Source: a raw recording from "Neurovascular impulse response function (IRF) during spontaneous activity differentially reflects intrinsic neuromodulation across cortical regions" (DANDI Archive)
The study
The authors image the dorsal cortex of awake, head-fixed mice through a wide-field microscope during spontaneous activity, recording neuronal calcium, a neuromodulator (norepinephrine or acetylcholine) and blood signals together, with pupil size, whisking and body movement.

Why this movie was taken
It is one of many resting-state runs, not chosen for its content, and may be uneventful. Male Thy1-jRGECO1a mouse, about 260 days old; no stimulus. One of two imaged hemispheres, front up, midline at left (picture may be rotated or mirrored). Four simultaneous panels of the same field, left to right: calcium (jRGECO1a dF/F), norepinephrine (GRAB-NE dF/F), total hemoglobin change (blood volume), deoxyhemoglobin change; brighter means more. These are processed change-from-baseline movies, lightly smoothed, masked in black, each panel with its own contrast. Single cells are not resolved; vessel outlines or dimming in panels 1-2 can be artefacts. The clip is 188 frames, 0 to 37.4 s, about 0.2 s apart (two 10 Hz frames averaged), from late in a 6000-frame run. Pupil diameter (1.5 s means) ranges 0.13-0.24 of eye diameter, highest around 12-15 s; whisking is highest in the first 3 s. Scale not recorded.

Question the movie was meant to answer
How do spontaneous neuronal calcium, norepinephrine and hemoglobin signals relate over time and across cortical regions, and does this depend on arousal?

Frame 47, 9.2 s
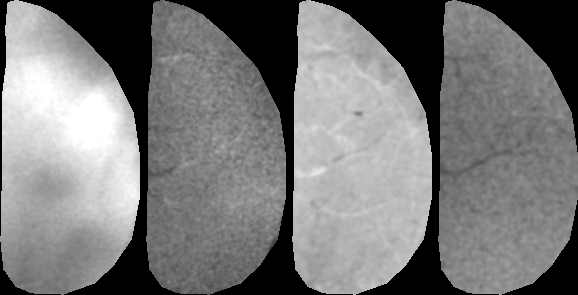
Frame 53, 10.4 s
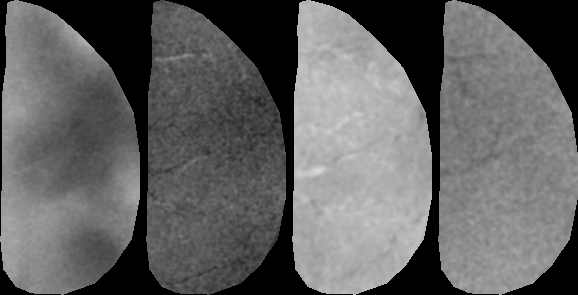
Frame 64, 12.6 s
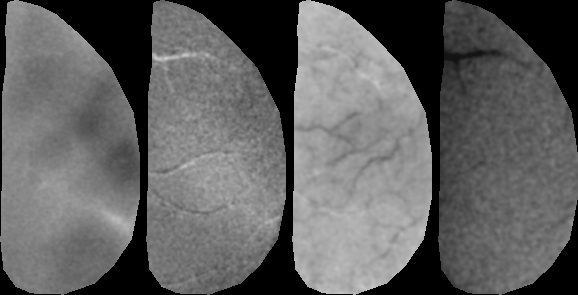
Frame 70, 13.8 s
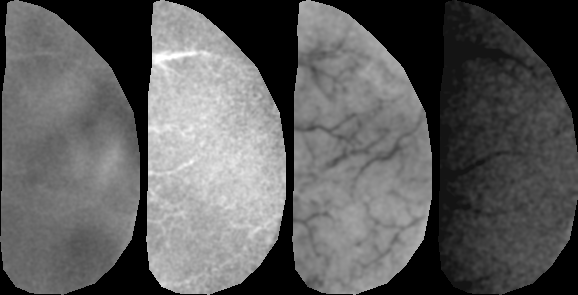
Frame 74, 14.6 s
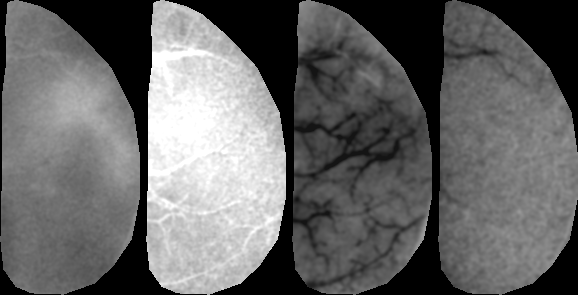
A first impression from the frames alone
Similar pyramidal bursts draw very different blood-volume responses depending on when they occur. Seen: the 9.2 s burst is one of the brightest and broadest in the clip, and the burst sweeps on to posterior cortex at 9.6 s. Total hemoglobin then stays only slightly above baseline and few arterial branches brighten. The calcium at 34-35 s looks no stronger, yet posterior and central arteries and tissue swell to about +3 uM, and the 31.2 s burst gives about +2 uM. GRAB-NE is near its clip minimum during the large responses, but it is also fairly low at 9-10 s. Sensor level alone may therefore not set the gain. Inference: neurovascular gain is a slow state variable, such as recent constriction history, arterial tone, or an area-specific capacity to dilate. The notes describe each response but do not compare gains.

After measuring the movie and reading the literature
Unequal blood responses, no slow gain needed here
In one 37-second clip, brain-activity bursts of similar size were followed by very different blood-volume changes; the differences go along with simultaneous changes in a norepinephrine signal, as the authors report in general terms, and no slow change in vessel responsiveness was needed, but whether norepinephrine causes them is untested.

The tests that would settle cause could not be run: no manipulation of norepinephrine, no raw sensor frames, no full 6000-frame run. What follows is correlation in one clip, checked in five others.

The difference is real. In frontal-central cortex the 9.2 s burst (peak calcium +5.9%) is followed by +0.17 uM of hemoglobin and the weaker 31.2 s burst (+2.7%) by +1.96 uM; posterior cortex gives +3.1 uM after only +2.1% calcium at 34-35.6 s. Display clipping at 9.2 s and 36 s works against this contrast, and fixed regional gain does not explain it.

The framing fails. The early epoch dilated by about 2 uM after the 8.0 s burst, and the 9.2 s burst followed on top. A late burst at 28.6 s was equally ineffective although norepinephrine was low.

A slow vascular gain is not needed in this clip. A model with fixed calcium and norepinephrine weights explains 69-86% of held-out hemoglobin variance in four regions; four kinds of gain term improved it in 0 of 16 tests, while the same test found an injected gain of 0.5 uM per SD in 6 of 6 simulations. Held-out predictions order the five bursts exactly in 2 of 4 regions. In 85 pairs matched for calcium peak and mean, response differences follow the norepinephrine change (r -0.90); ten-second history is weak (r -0.28, p 0.10).

Several results limit this reading. Calcium adds little to norepinephrine in the main clip (0.00-0.06). At 34.8 s hemoglobin jumped before norepinephrine had fallen much. At 28.6 s central norepinephrine fell and hemoglobin did not rise. The matched-burst relation reaches p<=0.02 in only 3 of 5 other movies, is absent in rec_16124005, and two of those three show strong fast norepinephrine-hemoglobin covariation (-0.71, -0.78), as absorption would give. Requiring norepinephrine to lead by 0.6 s destroys the fit in all 4 clips from other mice but not in the two from this mouse. The conclusion is therefore limited to Thy1_186, and some absorption in the sensor panel may contribute even there. Pre-burst volume predicts responses here but in 0 of 5 other movies, and some gain terms helped in other movies, so gain is unneeded here, not excluded in general.

The dataset's abstract already states that calcium alone fails at high arousal and that calcium plus norepinephrine predicts hemodynamics; additive pupil-linked global components are also known. What remains new is only the absence of a needed gain term in these few bursts.

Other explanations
(a) Slow vascular gain (first reader), about 8% for this clip. For: 28.6 and 31.2 s bursts share territory, NE is low in both and the central NE fall was not smaller at 28.6 s, yet responses differ. History effect r -0.28, p 0.10. Against: they are 2.6 s apart, too fast for a slow state; 0 of 16 gain tests. In other movies some gain terms helped (time gain in rec_16124016: 0.65 to 0.71, 0.68 to 0.75, 0.68 to 0.77; rec_16124005 frontal-central 0.33 to 0.38; NE gain in rec_16124017 posterior 0.43 to 0.49), so gain change is not excluded generally; only these forms were tested.
(b) Blood absorption left in the NE panel: about 40% that it contributes materially to the NE term here, likelier than not in the 4 clips of other mice. For: near-zero lag; fast NE-HbT correlation -0.71, -0.78 (Thy1_288), -0.44, -0.24 (the Thy1_280-vessel clips); vessels visible in NE maps. Against in main: fast correlation -0.11; fine-scale slope -0.11 % per uM against -0.33 coarse and -0.58 global; NE fall without HbT rise at 28.6 s. If true, the calcium-only account fails and the cause of the unequal responses stays unknown.
(c) Return toward mean volume: main pairs follow pre-burst HbT (r -0.79), but 0 of 5 other movies do so significantly (r -0.16, 0.48, -0.08, 0.25, -0.57). In main a negative pre-HbT effect also appears at random times (-0.29 versus -0.49 at bursts).
(d) Fixed posterior gain as sole cause: excluded, since frontal-central alone gives +0.17 then +1.96 uM.
(e) Drowsiness (pupil 0.16-0.18 late): cannot tell without EEG.

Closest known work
Nearest opened: Dandiset 001211 record, same data, same Ca+NE explanation; left over are only the single-burst pairs and the failed search for a gain term. PMC4922613 (passages opened): awake-mouse hemodynamics as local plus global additive components, the global one correlated with pupil, noradrenergic tone suggested; no calcium or NE recorded, and stimulus-driven. PMC7758068 (passages opened): arousal state changes blood-volume fluctuations and neural-hemodynamic correlation; LFP and sleep, no NE sensor. PMC12516802 (passages opened): review, locus coeruleus can lower or raise flow. PMC11177117 (passages opened): similar imaging method with GRAB-ACh and hemoglobin correction. PMC8802326 and PMC9235295: abstracts only.

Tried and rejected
Fixed regional gain. Calcium-only models. Gain terms: Ca x NE, Ca x slow NE, Ca x slow HbT, Ca x time. 10 s HbT history. The first event regression exaggerated the pre-HbT effect because its windows abutted (-1.18, then -0.49 with separated windows). Kernel widths in a check were chosen in sample; the lagged models of checks avoid that. A looser matching (calcium peak only) gave dNE r -0.85 in main, -0.10 in rec_16124005, -0.51 to -0.73 in the other four. Needed but not possible: the full 6000-frame run, raw GRAB frames or a sensor-dead control for absorption, and EEG.

